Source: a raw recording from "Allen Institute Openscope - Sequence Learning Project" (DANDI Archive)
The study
Head-fixed mice on a running wheel passively watch three 2 s natural movie clips (A, B, C) while four visual cortical areas are imaged at two depths each. It asks whether cortical neurons come to predict a learned sequence, and whether this is common to several areas.

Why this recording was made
It is one of many, not chosen for its content. It is 2 min into a random-order session after three A-B-C training sessions. Awake male mouse 695164 (Cux2-CreERT2;Camk2a-tTA;Ai93), two-photon, lateromedial visual cortex (LM), 239 µm deep. GCaMP6f in upper-layer excitatory neurons brightens when a cell fires. Left: fluorescence. Right: dF/F against each pixel's clip median, 0% black to +70% white; flickering speckle is noise. 1.21 µm per pixel; 142 frames, about 0.42 s apart, each averaging 4 raw frames, so fast changes are blurred. Motion-corrected and smoothed; bleaching uncorrected. Onsets (s): A 0.8, 2.8, 4.8, 10.8, 24.8, 30.8, 32.8, 38.8, 46.8, 58.8; B 12.8, 16.8, 28.8, 48.8, 50.8 (one already on at 0 s); C 8.8, 14.8, 22.8, 26.8, 34.8, 36.8, 44.8, 56.8; grey 6.8, 18.8, 20.8, 40.8, 42.8, 52.8, 54.8. Running: 17-47 cm/s (3 s means).

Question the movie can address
Which cells, if any, change brightness, when, and is there any relation to the clips, grey screen or running?

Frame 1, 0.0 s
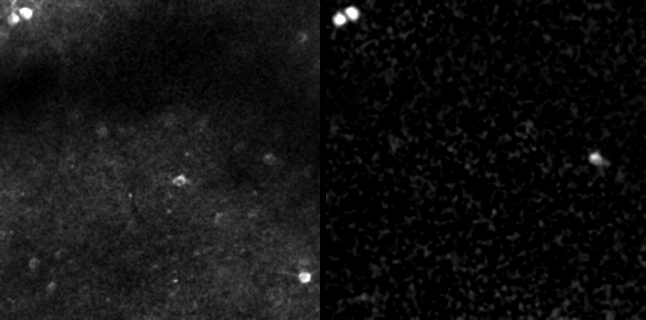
The tissue is layer 2/3 of LM, a higher visual area that receives input from primary visual cortex. Its excitatory neurons carry GCaMP6f: spikes open voltage-gated calcium channels, calcium binds the sensor, and fluorescence rises quickly and then decays over several hundred milliseconds, so brightness lags and smooths firing. Most of these neurons are known to fire sparsely, driven by visual features and modulated by running. The experiment tests whether clips learned as A-B-C evoke altered responses when their order is scrambled.

Clip B is already on, and only three somata are clearly above their own baselines: two abutting neurons at the corner of the field, beyond the dark band, and a lone neuron that is dim in raw fluorescence. The rest of the population is near baseline. The ring-shaped soma mid-field, with sensor in the cytoplasm and little in the nucleus, and the very bright soma near the opposite edge show no dF/F signal, so their brightness reflects sensor content or steady calcium, not a current transient. The broad dark band is probably the shadow of a surface vessel, which would hide cells beneath it. Clip B might drive the three active cells, but they could have started firing before the recording; one frame cannot separate clip, running and spontaneous activity.

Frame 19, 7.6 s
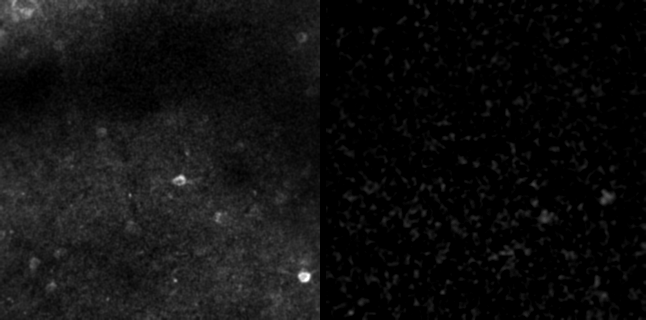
Individual neurons fire in brief, separate bouts while most visible somata stay near baseline, the sparse activity expected of layer 2/3. The abutting pair loses its dF/F signal by 1.3 s, so its firing had stopped or dropped sharply and calcium was cleared. The lone neuron also falls silent, then is active at 2.1-2.5 s, late in the first clip A. A neuron close to it fires two separate bouts: it rises at 4.6 s, peaks at 5.0 s, falls to about 15% by 5.9 s, then climbs again to about 90% at 6.7 s and is nearly faded at 7.6 s, under grey.

Both bouts begin 1.5-1.8 s into an A, the second and the third, and only a faint rise comes late in the first, so A's closing passage may drive this neuron with variable strength. Two dimmer cells repeat with A more evenly. One inside the dark band brightens by about 15-25% at 0.6-1.0 s into each of the three As, and one at the band's edge does so around the end of each, at 2.5-2.9, 4.6-5.0 and 6.7 s. That regularity favours visual drive, though other clips are needed for comparison. No population-wide rise accompanies the clips, and grey brings only a quieter field.

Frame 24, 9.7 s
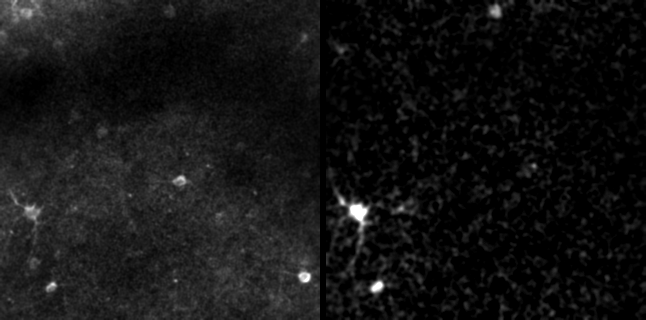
A few neurons fire one after another once clip C starts at 8.8 s, after a nearly silent grey period. One soma, faintly visible at rest, is strongly active at 9.3 s and stays bright at 9.7 s. By then a neighbour has gone from undetectable to the top of the dF/F scale within one frame, and a third soma has lit up at the far margin of the field, across the dark band.

The neighbour's calcium rise also fills its dendrites. This probably reflects a burst of spikes propagating back and opening dendritic calcium channels, though synaptic input could contribute. Steady neurons elsewhere argue against a focal shift bringing it into view.

The staggered onsets suit cells driven by different moments of the clip, but this is the first C here, so chance or running remains possible. A weaker neuron mid-field rises at 8.4–8.8 s, beginning under grey, so C did not start it.

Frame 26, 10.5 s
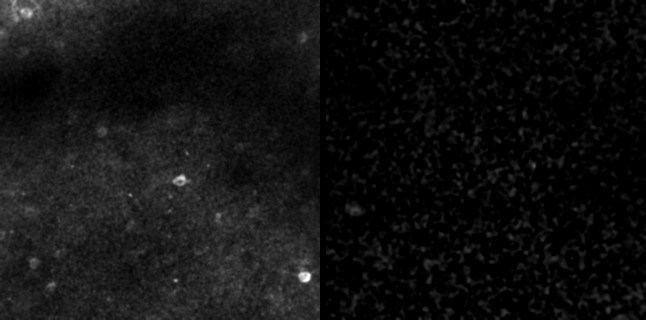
The burst of activity in clip C ends while the clip is still playing, so these neurons were active for only part of it. By 10.1 s the far-margin neuron is at baseline and the first-active soma has almost faded. The neighbour's dendrites have lost their signal while its soma stays bright, leaving only a trace at 10.5 s. Falls this steep suggest firing had stopped or dropped sharply by about 9.7 s, leaving pumps and exchangers to clear calcium. Thin dendrites, with more membrane per volume, probably clear faster, though their weaker signal also sinks into noise sooner.

A fourth neuron, inside the dark band, is above baseline only at 10.1 s, a short event probably reflecting few spikes. The shadow therefore dims cells rather than hiding them all, as I first suggested.

Brief, staggered firing fits tuning to particular clip moments, but spontaneous bursts would look the same. The C at 14.8 s offers a test.

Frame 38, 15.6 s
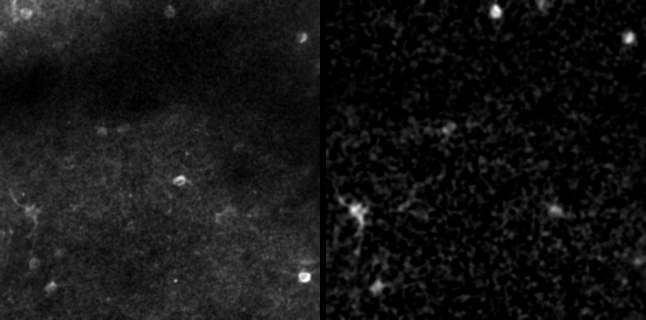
The second clip C re-engages the dendrite-filling neuron, favouring stimulus-linked firing over chance. This neuron is at baseline at 14.7 s but strongly active at 15.6 s, 0.8 s after C began, and calcium again fills its dendrites. The far-margin neuron and the first-active soma of the first C are lit with it, the latter at about 35%, roughly half its earlier level. A soma beyond the dark band lit slightly sooner, at 15.1 s, and several weaker cells join while the large steady cells do not.

The first C followed grey; this one happens to complete the trained A-B-C order. These neurons therefore do not need the preceding B to respond, though two trials cannot show whether order changes their strength.

Between the two Cs, a neuron of the corner pair is at about 77% by 10.9 s, 2.1 s after the first C began and only 0.1 s into A, so it probably fired around C's end. It fades through 13.5 s with a smaller second rise at 12.6 s. The lone neuron is strongly active at 12.2 s, 1.4 s into A, matching its phase in the first A. The pair is quiet at 13.9 s during B, which weakens my suggestion that B drove its initial activity.

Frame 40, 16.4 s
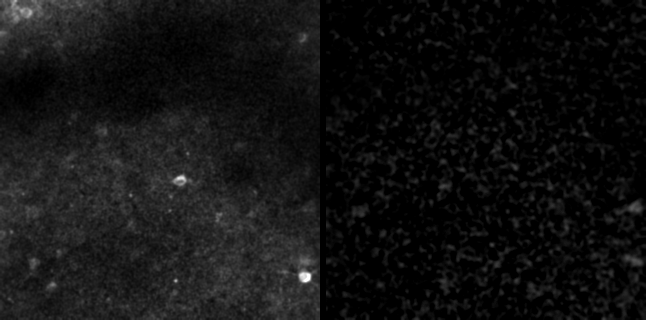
The dendrite-filling neuron repeats the course of its first clip C response, strengthening the link to a moment in the clip. Its soma climbs to the top of the dF/F scale at 16.0 s, 1.2 s into C, as its dendrites fade, and only a trace remains at 16.4 s, with C still playing. In the first C, the dendrites also faded by 1.3 s and the soma was nearly dark by 1.7 s. That makes a response to a particular visual feature more likely than a sustained response to the clip, although two trials remain few.

The soma brightening as the dendrites dim fits faster calcium rise and clearance in thin processes, perhaps with a few late somatic spikes.

The cells lit alongside it fade sooner: by 16.0 s the far-margin neuron has dropped to under 20%, and the early soma and the other soma beyond the dark band to about 10%. The far-margin and early neurons also faded ahead of it in the first C. With the steady somata unchanged, an end to firing explains this better than a depth shift.

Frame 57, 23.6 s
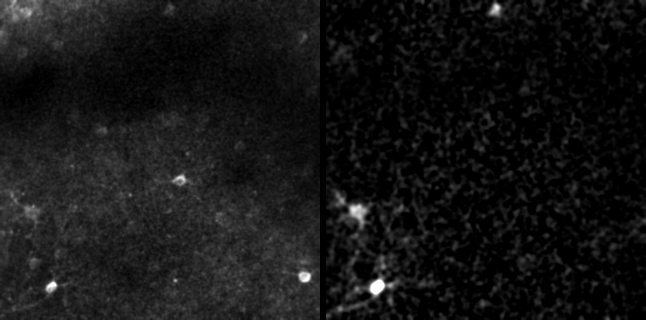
The third clip C re-engages the dendrite-filling neuron, making a stimulus-locked response to a moment in C much more likely than chance. It is active with calcium in its processes at 23.6 s, 0.8 s after onset, matching its 0.8-0.9 s timing in the first two Cs. Its soma and dendrites are again lit together, as expected early in its response. A brighter nearby soma, the first-active cell of the first C, now has calcium in its own dendrites, and the far-margin neuron is active too. That early soma reaches nearly 150% here, after grey, but only about 35% at the same 0.8 s phase of the second C, which followed B. Context may therefore scale its response, but two trials cannot establish this.

The sampled grey moments at 18.9-22.3 s are nearly silent, so a second grey period supports lower activity without clips. One corner-pair neuron is already at about 74% at 16.8 s, just as B starts and 2.0 s after C began, the same delay as after the first C. It decays through B, so C's end, not B, probably triggered it. Its abutting partner then brightens in its own right at 17.7-18.5 s, 0.9-1.7 s into B, as it did in the opening B, but it was silent in the other B.

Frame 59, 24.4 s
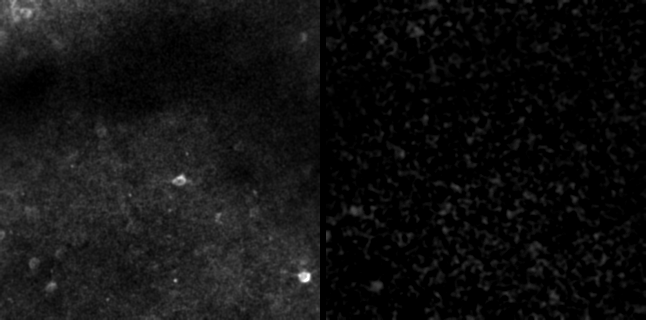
The dendrite-filling neuron completes the same response for a third time, now strong evidence that it is locked to one passage of clip C. Its soma reaches the top of the dF/F scale at 24.0 s, 1.2 s into C, as its processes dim, and only a trace remains at 24.4 s with C still playing. This matches the second C almost frame for frame. A running-driven burst would be unlikely to realign so closely three times.

The brighter neighbour is ahead of it: its soma has dropped steeply and lost its dendritic signal by 24.0 s, while the dendrite-filling soma is still rising. The far-margin neuron has also nearly faded. The same order followed the first C, which suggests these cells prefer slightly earlier features in the clip, or receive their drive sooner. The large steady somata hold their brightness, making a focal shift an unlikely cause. Firing probably ended by about 24.0 s, leaving calcium clearance to finish the decline.

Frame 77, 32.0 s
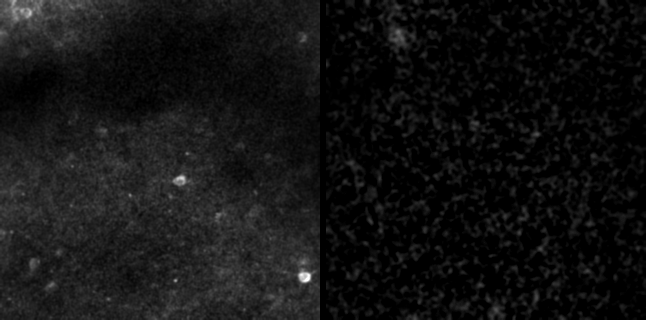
The fourth clip C drives the dendrite-filling neuron again, now directly after A. It is at baseline at 27.3 s, reaches about 70% with calcium in its proximal dendrites at 27.8 s, 1.0 s after onset, and is down to its late trace at 28.2 s. It therefore needs neither grey nor B beforehand. The early and far-margin neurons also join, from 27.3 s, but the early one reaches only about 28%, far below its response in the C that followed grey.

The corner neuron follows C rather than A or B. It is dark at 24.4 s and at the top of the scale at 24.8 s, 2.0 s after the third C began and just as A starts, then decays through A. It rises anew at 28.6 s, 1.8 s into the fourth C, in the frame that spans the change to B, and peaks at 29.0 s. Its bouts late in C or early in the next clip therefore share one cause: C's closing passage or its end.

Within A, the dim neuron in the dark band is weakly active at 25.7 s and the one at the band's edge at 26.5-26.9 s, their usual phases. The lone neuron is only weakly active at its usual late-A phase here. It also lights briefly in C at 27.8 s, so its link to A is not exclusive.

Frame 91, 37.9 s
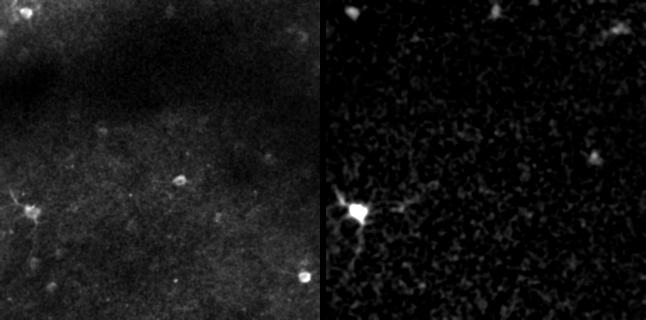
The dendrite-filling neuron answers two clip Cs in a row, extending its lock to one passage of the clip. It reaches about 96% at 35.8 s, 1.0 s into the fifth C, is silent by 36.6 s, then reaches about 120% at 37.9 s, 1.1 s into the sixth. Such full clearance and recruitment at the same phase suggests two separate bursts without obvious adaptation. Having now responded after grey, B, A and C itself, it appears driven by the clip's content. The early neuron precedes it both times, at 35.3 and 37.4 s, with modest peaks of about 40-50%.

The corner neuron again rises late in C, at 36.6 s, 1.8 s after the fifth C began, and is at the top of the scale at 37.0 s with calcium in its processes. It fades as the next C plays.

Clip A has followers too. The lone neuron is strongly active at 32.4 and 34.5 s, 1.6-1.7 s into two successive As, the same late phase as in two earlier As, although it was weak or silent in three others. The dim band-edge neuron is again active around the end of both As, at 32.8 and 34.5-34.9 s. A's closing passage is therefore the likely drive, unreliable in one cell and regular in the other.

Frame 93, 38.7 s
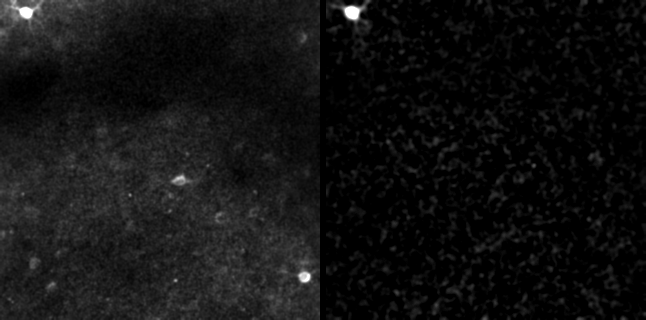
The corner neuron fires anew late in clip C, just as the dendrite-filling neuron's burst ends. The corner soma clears its previous calcium through 38.3 s, then reaches the top of the dF/F scale with calcium in its processes at 38.7 s, 1.9 s after C began. The next A starts at 38.8 s, within this averaged frame, which leaves too little time for A to evoke so strong a signal. The steady somata hold their brightness, so a depth shift would not explain a rise confined to one neuron.

Each of its bouts since the first C begins 1.8-2.1 s after a C onset, whether A, B or C follows. It probably responds to C's closing passage or to its end, with calcium outlasting the clip. A visual response to the end itself should lag by something like 70-90 ms, the latencies measured in mouse V1 and higher areas other than LM (PMC10619982), so the earliest rises lean toward the closing passage, but the 0.4 s averaging does not settle it.

The dendrite-filling neuron shows only its usual somatic trace at 38.3 s and is silent by 38.7 s, so the two neurons are active at successive phases of C.

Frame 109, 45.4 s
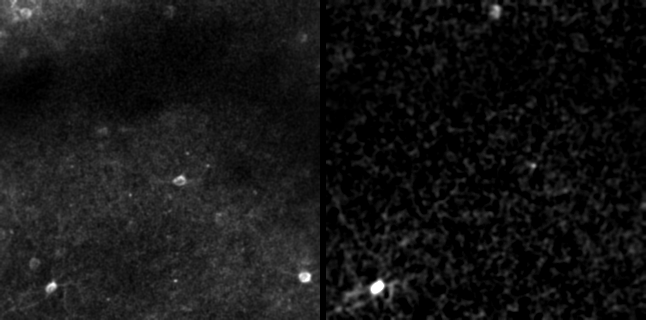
Clip C, returning after 4 s of grey, recruits the earlier member of its responding group. The early neuron is at baseline at 44.2 s and at the top of the dF/F scale at 45.4 s, 0.6 s into C, with calcium spread through its branching dendrites. The far-margin neuron joins it, as in previous Cs. The dendrite-filling neighbour is not yet active, which fits its later phase. Recurrence of the same cells supports drive by C's opening passage.

The early neuron has now answered all seven Cs, but more strongly after grey: peaks of about 70-150% in these three, against 30-50% in the four that followed a clip. Grey might relieve adaptation or inhibition left by the previous clip, though sparse sampling of each peak adds scatter.

Before this, the lone neuron gives its strongest response yet, near 100% at 40.4 s, 1.6 s into A, and decays as grey begins. It has fired strongly at this late phase in five of eight As. The dim band-edge neuron follows at 40.8 s, as around the end of every earlier A. The corner neuron fades by 40.4 s and has no comparable bout without another C. The sampled grey moments are then nearly silent.

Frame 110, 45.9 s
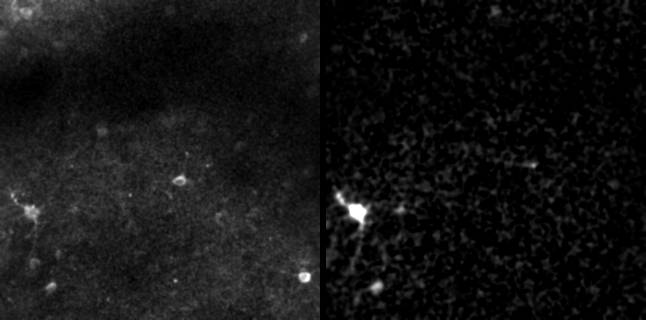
Clip C's activity passes from the early neuron to the dendrite-filling neuron, repeating the order of earlier Cs. The dendrite-filling neuron shows no signal at 45.4 s, yet by 45.9 s, 1.1 s into C, its soma is at the top of the dF/F scale and calcium fills a thick proximal process and a thinner dendrite. It has now fired a clear burst in all seven Cs, at about 70-120%, with no sign that grey beforehand strengthens it as it seems to strengthen the early neuron.

Over the same interval the early neuron's soma falls steeply and its dendrites lose their signal, while the far-margin neuron drops to under 20%, so both had probably stopped firing or slowed sharply. The lag between the two neurons, several hundred milliseconds, is far longer than a synaptic delay, making direct relay an unlikely explanation; each probably responds to its own passage of the clip. The steady somata hold their brightness, so a focal shift does not explain the exchange. If the corner neuron follows C's end, it should fire after about 46.7 s.

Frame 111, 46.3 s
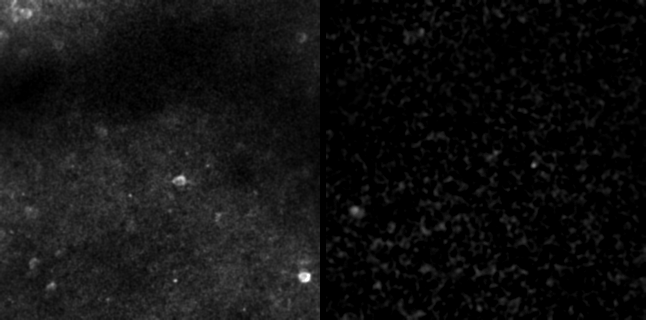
Clip C's middle-phase burst is over while the clip still plays, leaving the sampled population briefly quiet. The dendrite-filling neuron drops from the top of the dF/F scale to a weak somatic trace of about 20% in one frame, and its processes lose their signal. It probably stopped firing, or nearly so, around 45.9 s, because GCaMP6f can fall this far in about 0.4 s only if little new calcium enters. The early neuron is now near baseline, so both members of the sequence have finished.

This trace, 1.5 s into C, matches the one 1.4 s into the fourth C, which also followed a clear burst one frame earlier. Such repeatable decay suggests a burst of similar brief duration each time. The mid-field soma's brightness hardly changes, so a depth shift is unlikely to explain the drop. The corner neuron is still silent, as expected before C's closing passage; its prediction remains untested.

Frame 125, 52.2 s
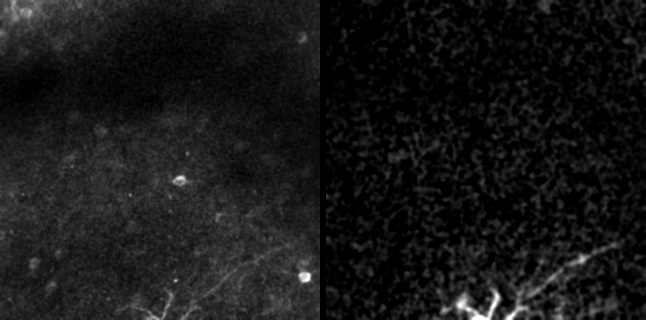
The corner neuron passes the test set earlier: silent at 46.3 s, it is already near 60% at 46.7 s, 1.9 s after C began, holds at 47.1 s and is close to baseline by 48.4 s. Its rise falls in the frame that spans the change to A, leaving A too little time to evoke it, so the neuron probably fired around C's closing passage or its end. It stays silent through the two Bs that follow, further supporting a link to C. The dim band-edge neuron is again active at 48.8 s, at the end of A, although the lone neuron is silent throughout this A.

A neuron whose soma lies at or beyond the field's edge then becomes strongly active late in the second B. Between 51.7 and 52.2 s, calcium fills several branches and one long, thin dendrite, also newly visible in raw fluorescence. Such extensive filling probably reflects a spike burst invading the arbor, perhaps with dendritic spikes. The steady somata hardly change, arguing against a focal shift. The same arbor was dark 1.3 s into the preceding B, so B alone does not reliably drive it; spontaneous firing, running or repetition could contribute.

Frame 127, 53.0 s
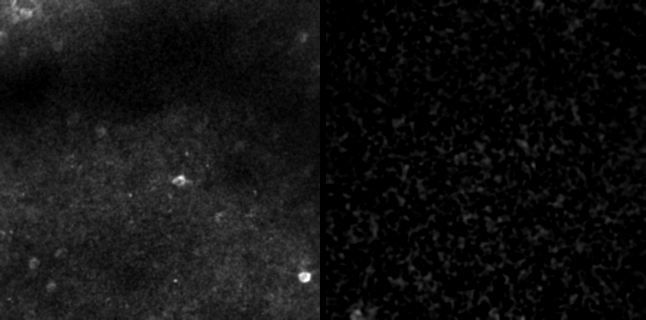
The arbor's calcium event ends while clip B is still playing. Its branches, including the long thin dendrite, are strongly lit at 52.2 s but down to about 10% at 52.6 s, 0.2 s before grey begins, so loss of the clip did not end it. Calcium influx had probably stopped by about 52.2 s, and pumps and exchangers in these thin processes cleared most of the rest. The drop is steep even for dendrites, but the mid-field soma looks the same across it, so a focal shift is unlikely.

A soma at the far margin across the dark band then brightens briefly at 52.6 s and nearly fades by 53.0 s. It lies well apart from the far-margin neuron recruited in C, which stays at baseline, so that neuron's link to C is unaffected. The same spot was weakly active early in the second C, so this cell shows no preference yet. Another soma at the near margin is weakly above baseline at 53.0 s, 0.2 s into grey, more likely from late B firing than from a grey response. The rest of the population is near baseline, as in earlier grey periods, although that quiet began before the clip ended.

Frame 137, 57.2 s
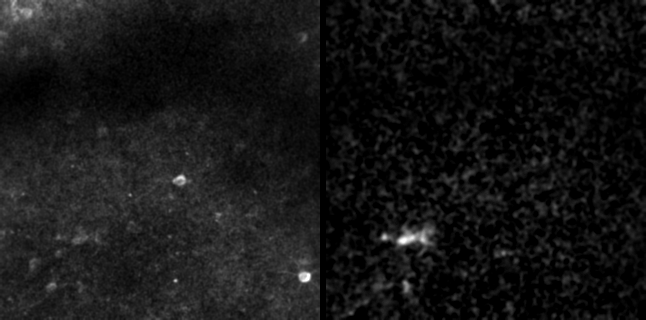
Clip C's opening passage probably recruits neurons again, after nearly 4 s of grey in which no soma gave a clear calcium event. At 57.2 s, 0.4 s into the eighth C, an irregular, branched group of processes is brightly lit, with weaker signals in neighbouring structures. None of this was present at 56.8 s. The early neuron's soma, well apart from these processes, is only beginning to brighten, so they probably belong to another cell whose soma lies above or below the plane. The same patch glowed faintly 0.2-0.5 s into the three earlier Cs that followed grey, at 9.3, 23.1 and 45.0 s, but also at 29.0 s just after a C, so its tie to C's opening is tentative.

A depth shift is a weaker explanation. During grey, two tiny, widely separated puncta appear together from 56.0 s, more like shared tissue motion than firing, but the processes stay dark until 57.2 s and the mid-field soma keeps its brightness and shape. A burst rapidly filling dendrites remains the likelier cause, given the signal's strength and timing.

The dendrite-filling neuron should follow at about 57.7-58.0 s.

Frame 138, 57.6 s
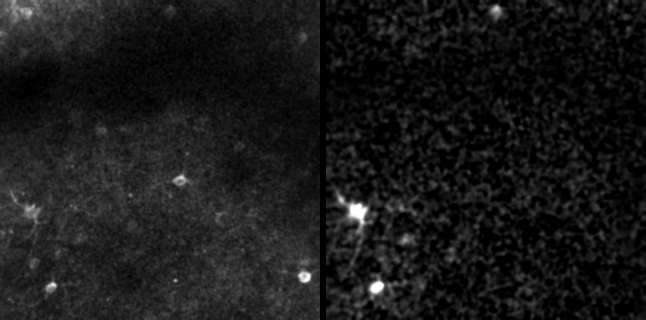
Clip C drives its responding group for the eighth time. A star-shaped soma, the dendrite-filling neuron, goes from undetectable to the top of the dF/F scale within one frame, 0.8 s into C, as calcium fills a thick proximal process and a long thin dendrite. This matches its 0.8-0.9 s phase in earlier Cs, and dendrites lit with the soma indicate an early stage of its burst.

The early neuron, visible at rest, also saturates, and the far-margin neuron is active again. The early soma had begun to brighten faintly at 57.2 s, so it again starts ahead of its neighbour. It reaches about 90%, in line with its stronger responses after grey.

The processes lit at 57.2 s leave only a weak remnant, separate from both bright somata, so they belong to another cell and their event was brief. Shared tissue motion cannot easily explain them, because the puncta that betray such motion had appeared more than a second earlier. Nor would it explain this saturating, phase-matched group. The corner neuron should follow after about 58.7 s.

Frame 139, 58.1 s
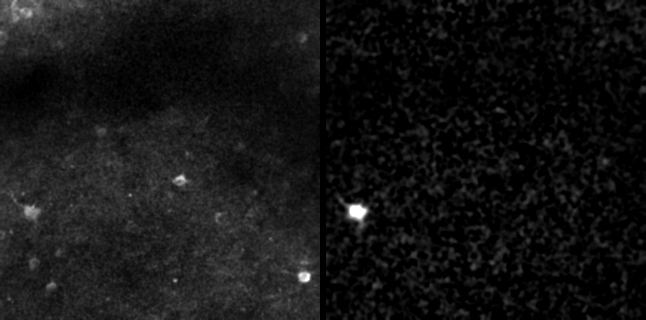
Clip C's response narrows to the dendrite-filling neuron, 1.3 s after onset, just as it did in the first, second and third Cs. Its soma stays at the top of the dF/F scale and looks rounder and more evenly filled in raw fluorescence. Its long thin dendrite has fallen into the noise, leaving only weak stubs of the proximal processes. Calcium influx probably slowed or stopped shortly after 57.6 s. Thin processes then cleared first, while the larger soma, still saturating the display, retained calcium.

The compact soma, probably the early neuron, falls from saturation to near baseline within one frame, and the far-margin neuron is dark too, preserving the order of earlier Cs. So steep a fall suggests a short burst that had ended by about 57.6 s. The steady bright soma near the opposite edge looks more filled, so a slight depth shift may contribute. The corner neuron is still silent, as expected before C's closing passage.

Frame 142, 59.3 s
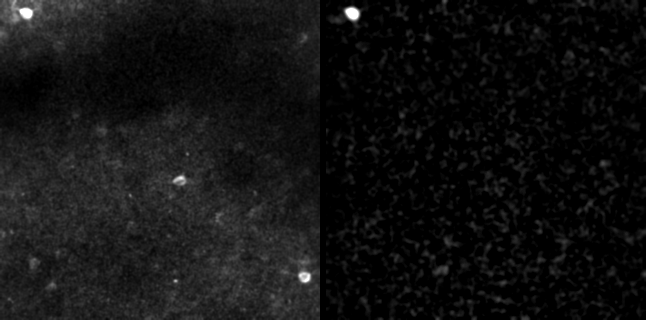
The corner neuron fires around the end of clip C, as predicted, and completes the clip's sequence for the eighth time. The dendrite-filling neuron is down to its usual somatic trace at 58.5 s, with the corner neuron still silent. By 58.9 s, 2.1 s after C began, the corner soma is at the top of the dF/F scale and calcium fills several dendrites around it, probably from a spike burst invading the arbor. A had started only 0.1 s earlier, so it is an unlikely trigger. By 59.3 s the dendrites have cleared while the soma stays saturated, the same compartment order as in the dendrite-filling neuron.

The corner neuron has now been active after all eight Cs, whether A, B or C followed. That favours C's closing passage over expectation of a particular next clip. No C gave way to grey, however, so a response to the clip change itself is not fully excluded. The steady somata hold their brightness, arguing against both a focal shift and a field-wide effect of running.

